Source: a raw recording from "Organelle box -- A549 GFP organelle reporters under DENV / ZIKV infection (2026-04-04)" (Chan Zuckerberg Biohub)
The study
Live A549 human lung adenocarcinoma cells, each well carrying one GFP-tagged organelle marker, were imaged in 3D every 6 hours on a spinning-disk confocal under three conditions, one well each: uninfected, Dengue-virus-infected and Zika-virus-infected. The collection allows organelles and cell shape to be compared across conditions; nobody chose this field for what it shows.

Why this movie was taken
It is one of 9 uninfected control fields (well A1) for LAMP1, a lysosome marker. Left: LAMP1-GFP, maximum projection, which may not span the cells' whole depth, reduced in size, gamma 0.7, fixed contrast; the brightest parts can saturate. Right: label-free phase reconstructed from brightfield, one plane. Both show the same field, 0.352 µm per pixel. There are 5 frames, at 0, 6, 12, 18 and 24 h after the first; in infected wells filming began a few hours after virus was added, dose not given. Cells can move, divide or detach unseen between frames. Bleaching, drift and focus were not corrected. Fields of one well may overlap and are not independent replicates.

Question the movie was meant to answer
Without virus, what do the LAMP1-GFP signal and the cells' number, shape and arrangement look like over 24 h, and do they change?

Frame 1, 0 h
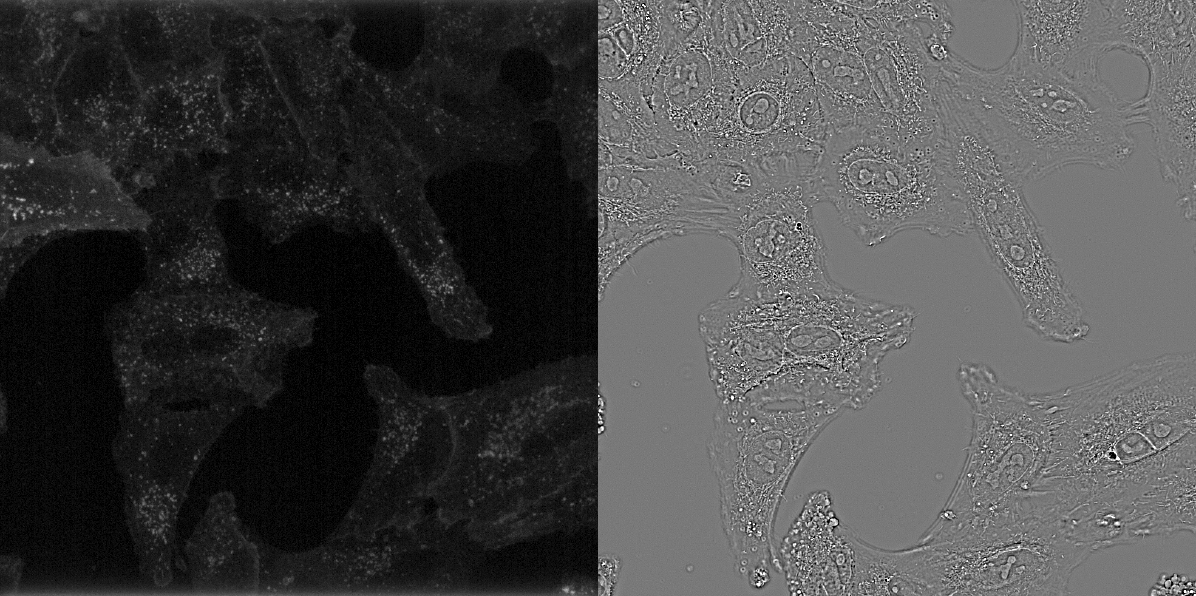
These A549 cells, a human lung carcinoma line with alveolar epithelial traits, are growing as an incomplete, virus-free sheet, the baseline against which Dengue and Zika effects can be judged. LAMP1 is a heavily glycosylated membrane protein of lysosomes and late endosomes. In HeLa cells most newly made LAMP1 visits the plasma membrane before being taken up to lysosomes, while some is reported to travel there directly (PMC13193097); motors move lysosomes along microtubules between the nuclear region and the periphery. The next 24 h will test how much this network and the cells' arrangement change through growth and migration alone.

At this first time point most cells look healthy: they are flat and well spread, with smooth nuclei and distinct nucleoli in phase. A few at the lower margin are instead compact and densely granular, so such cells are part of the starting culture. The sheet covers roughly two-thirds of the substrate; cells pack together along one side, while chains and elongated cells reach into open space, so there is room to move and divide. LAMP1-GFP marks many small, separate puncta, dense beside some nuclei and scattered in other cells, with nuclei left dark, as expected for lysosomes. Fainter signal across cell bodies and along some borders probably includes surface LAMP1 and out-of-focus or unresolved compartments. One cell beside a gap is clearly brighter overall, probably because it expresses more of the tagged protein.

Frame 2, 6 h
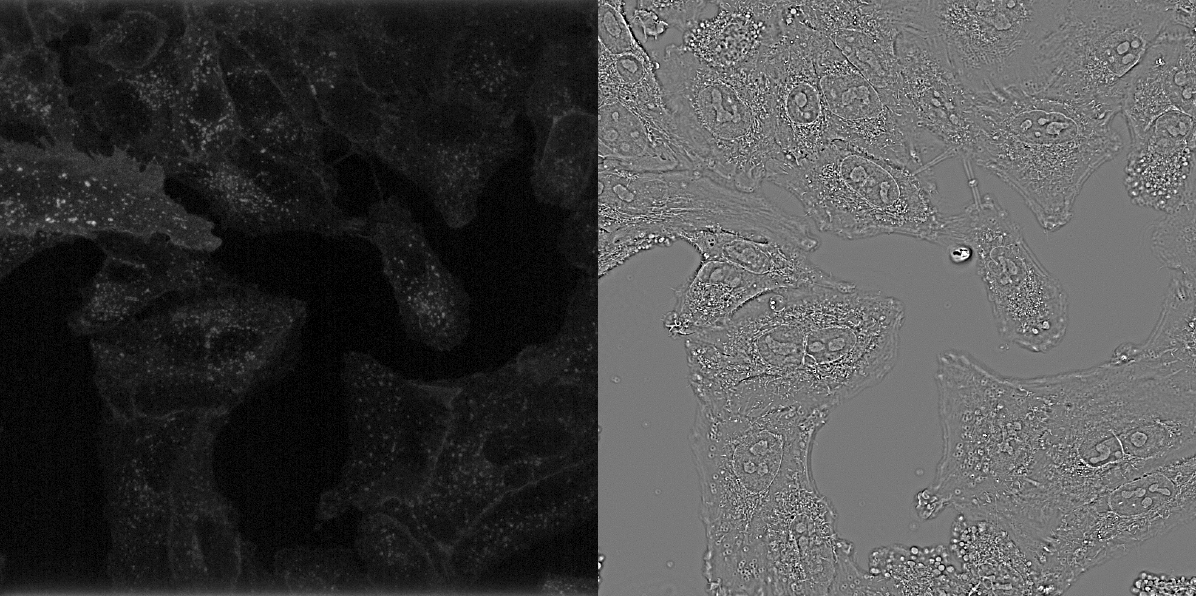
The sheet is rearranging by migration, each cell pushing its edge out or withdrawing it where there is free substrate. The strongly expressing cell has thrust a broad, ragged-edged protrusion roughly 30 µm toward the gap while its nucleus moved much less, so this is mainly front extension, probably driven by actin assembly. Puncta are sparse at this leading edge but its even glow remains, which supports some LAMP1-GFP being on the plasma membrane.

The long cell has shortened to a compact shape: its outer end stayed near its old position while the end within the sheet let go, leaving thin strands to its neighbours that are probably retraction fibres. The opposite cell group broadened its edge into the gap. In the chain below the strong cell, two cells with smaller nuclei lie side by side where one cell was; division would do this, but their unequal LAMP1 puncta and the 6 h step leave an arriving neighbour just as possible.

LAMP1-GFP still marks separate puncta around dark nuclei, so lysosomes seem to be carried along and redistributed as cells change shape, without gross swelling or collapse. More cells than before look rounder and densely granular in phase, without virus; their cause is unclear. I cannot confirm a division.

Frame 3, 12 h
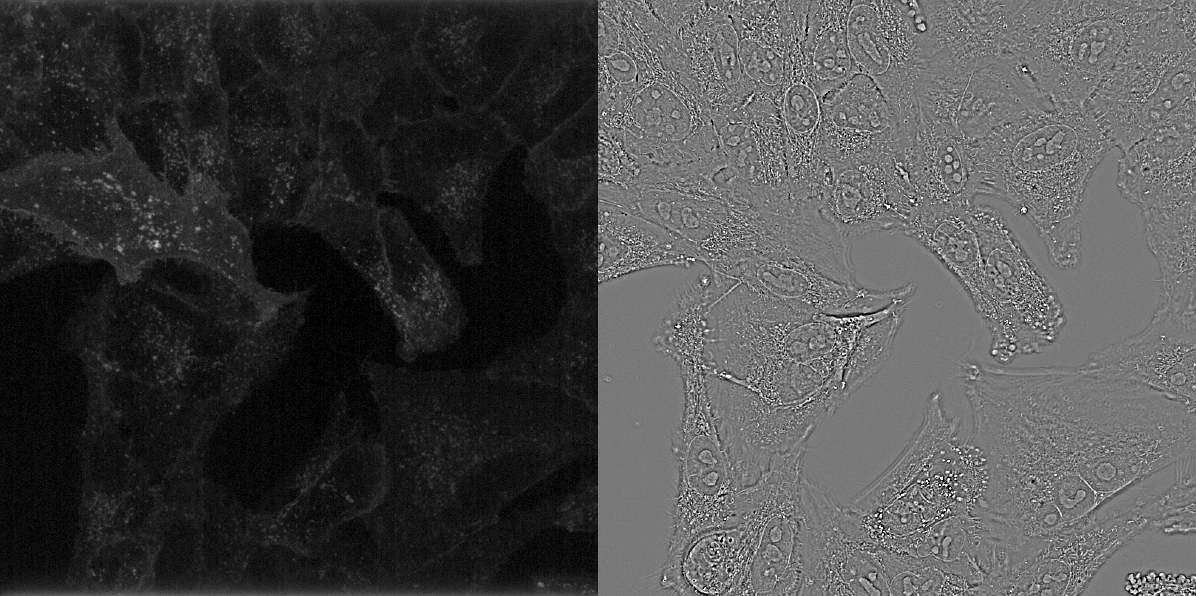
The sheet keeps closing its gaps by migration. The strongly expressing cell has moved as a whole: its nucleus followed and its tip advanced about 35 µm, now meeting or overlapping the lower cell group, and its puncta moved forward too. It also pushes a wedge between its upper neighbours. Its brightest lysosomes gather mostly behind the broad front, which keeps an even glow with few puncta. This again fits surface LAMP1, with lysosomes probably following the cell body along microtubules.

The compact cell has not stayed isolated. A dimmer cell with its own nucleus lies alongside and joins it to the sheet; their unequal LAMP1 signal favours a neighbour crawling out, but division remains possible.

Across the lower gap, one cell has spread into a smooth, thin sheet, and the LAMP1-lined border that separated it from a neighbour is gone, so that neighbour has probably moved or drawn in. A densely granular cell now lies beside it, next to a tapered process that may be its own or a spread neighbour's. It could be one of the rounded cells re-spreading or the missing neighbour contracting. Another cell near the lower edge is now round, with mitosis unproven. Lysosomes remain discrete throughout.

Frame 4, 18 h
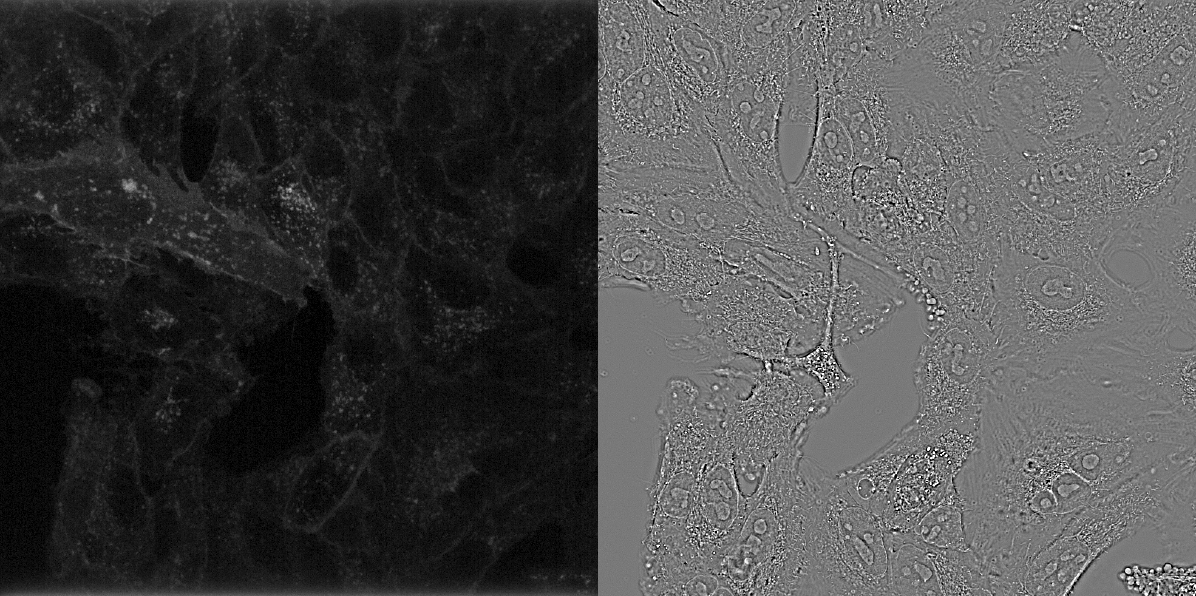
The sheet has now nearly sealed its right-hand gap: the pair of cells that stuck out into it is no longer separate, and cells cover the space except for a small round hole. Spreading and sliding from both sides probably did this; 6 h steps hide any division. Yet a new slit has opened among cells higher up, and the left gap now cuts between the upper and lower groups, so the sheet also tears or lets go locally, probably as moving cells pull on neighbours, while overall bare substrate still halved, from about 19% to 10%.

The strongly expressing cell has narrowed from a broad front into a tapering band. Its tip, now against the right-hand cells, advanced only about 5 µm, so the cell reshaped more than it travelled, perhaps because it met neighbours. Its surface-like glow persists, and puncta now reach well into its front half, so lysosomes have caught up with the front. One bright cluster sits beside its nucleus. Along its upper edge, a densely granular cell carries a compact cluster of bright lysosomes; it may be the former compact cell, but I cannot trace it.

A small, star-shaped cell with thin processes now stands out in phase, probably retracting or crawling over others. The round lower cell is no longer evident, so it may have re-spread, moved or divided. Elsewhere lysosomes remain discrete puncta beside dark nuclei.

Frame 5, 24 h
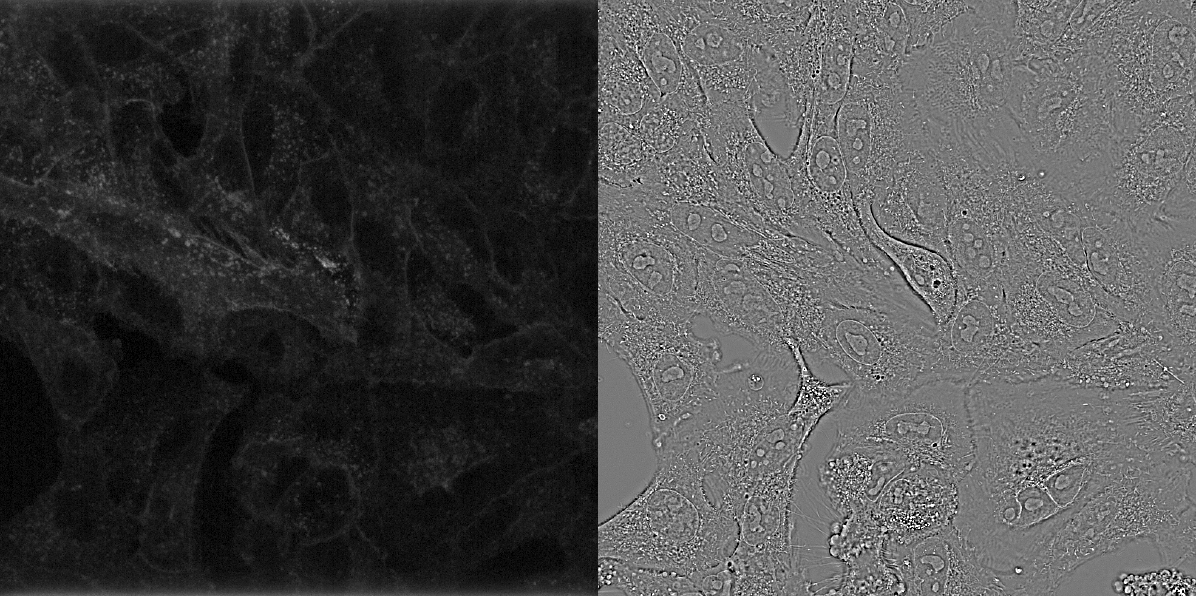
The sheet keeps closing its gaps, with bare substrate down from about 10% to 3%. Cells now cover most of the central gap: a dim cell lies against the lower side of the strongly expressing band, and a smooth, thin cell has spread up to meet it. The left gap has shrunk, the upper slit is shorter and the small round hole has closed. Spreading and crawling explain this; division stays unproven. Closure is not uniform: the remnant of the central gap has lengthened into a narrow cleft down through the lower group, where thin cells lay before. Fine strands cross it, probably retraction fibres left by a cell that pulled back.

The strongly expressing cell has lengthened, its tip advancing about 20 µm between its neighbours. Its bright cluster by the nucleus is gone; puncta still run along its front half. The granular neighbour has probably become a tapered cell, its bright lysosomes drawn into a streak.

Puncta stand out less than before, but the typical LAMP1 signal of cell-covered areas has not fallen. Focus, bleaching or changed cell height could explain this, so loss of lysosomes is not shown. Two granular cells beside the new cleft show bleb-like fragments, possibly dying or simply retracting. Thus, without virus, shape, arrangement and lysosome position all change over 24 h, while lysosomes stay discrete.

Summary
A549 cells grow as a migrating sheet. Each cell pushes out or withdraws its edge where there is free substrate, and lysosomes move with the cell body and along microtubules (known from other cells).

At 0 h the sheet was incomplete, with about 36% bare substrate; this fell at every step, to about 27, 19, 10 and 3%. By 6 h a strongly expressing cell had pushed a broad protrusion about 30 µm toward a gap, and a long cell had shortened, leaving thin strands to its neighbours. By 12 h the strong cell's front had reached the lower group, and another cell lay beside the shortened one. By 18 h the right-hand gap was nearly closed and the strong cell had narrowed, though a slit had opened higher up. By 24 h cells covered most of the central gap and the strong cell's tip had advanced about 20 µm more, while the left gap and slit had shrunk but remained and a new cleft crossed by fine strands had opened in the lower group.

LAMP1-GFP marked separate puncta around dark nuclei throughout. In the strong cell they gathered mostly behind the front at 12 h and reached farther forward from 18 h. Even glow at its front and lines at cell borders suggest some LAMP1 is on the surface.

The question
The movie answers this partly. Without virus, LAMP1-GFP stays mainly as discrete puncta, often beside nuclei, with faint cell-body and border signal (all frames). Mean signal in cell-covered areas falls only about 10% by 24 h and its median hardly changes, but the brightest puncta become fewer. Two other uninfected fields of this well also show fewer bright puncta. Focus, bleaching or cell height could explain that, so falling LAMP1 is not shown.

Shape and arrangement clearly change: cells extend, shorten, spread and round, and gaps mostly close (compare 0, 12 and 24 h). Those two fields close similarly, from about a third bare to about 5%, though fields may overlap. By eye, nuclei rise from roughly 25 to the upper 30s, but cells can enter the field and 6 h steps hide divisions, so growth is not separated from migration. Compact granular cells are present without virus from 0 h, and bleb-like fragments at 24 h. Three fields of one well cannot stand for independent cultures.

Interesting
1. A very flat cell in the lower right group seems to hold two closely pressed nuclei at 0 and 6 h, and about three from 12 h. No clear LAMP1-lined border runs between them, unlike many neighbouring cell contacts, which favours one multinucleate cell, from failed cytokinesis or fusion, or one lobed nucleus; a thin phase line between the nuclei keeps a tight cluster open. Tumour-derived lines are known to contain such cells (PMC5923373). Confidence is moderate. Nuclear and membrane markers filmed every 10 minutes would decide, and would help keep such cells from being counted as a virus effect.

2. The strongly expressing cell has an even glow at its protruding front, where puncta are few at 6 and 12 h. High expression may leave more LAMP1 on the surface, through which most new LAMP1 passes in HeLa cells (PMC13193097), or lysosome exocytosis may add membrane there. Surface LAMP1 is moderately likely; its route here is a guess. Antibody staining without permeabilization, compared with endogenous LAMP1, would test it.

3. A small star-shaped cell is seen at 18 and 24 h, held by thin processes. It could be crawling over neighbours, being extruded or dying. Confidence is low. A death dye with 3D membrane imaging would distinguish these.

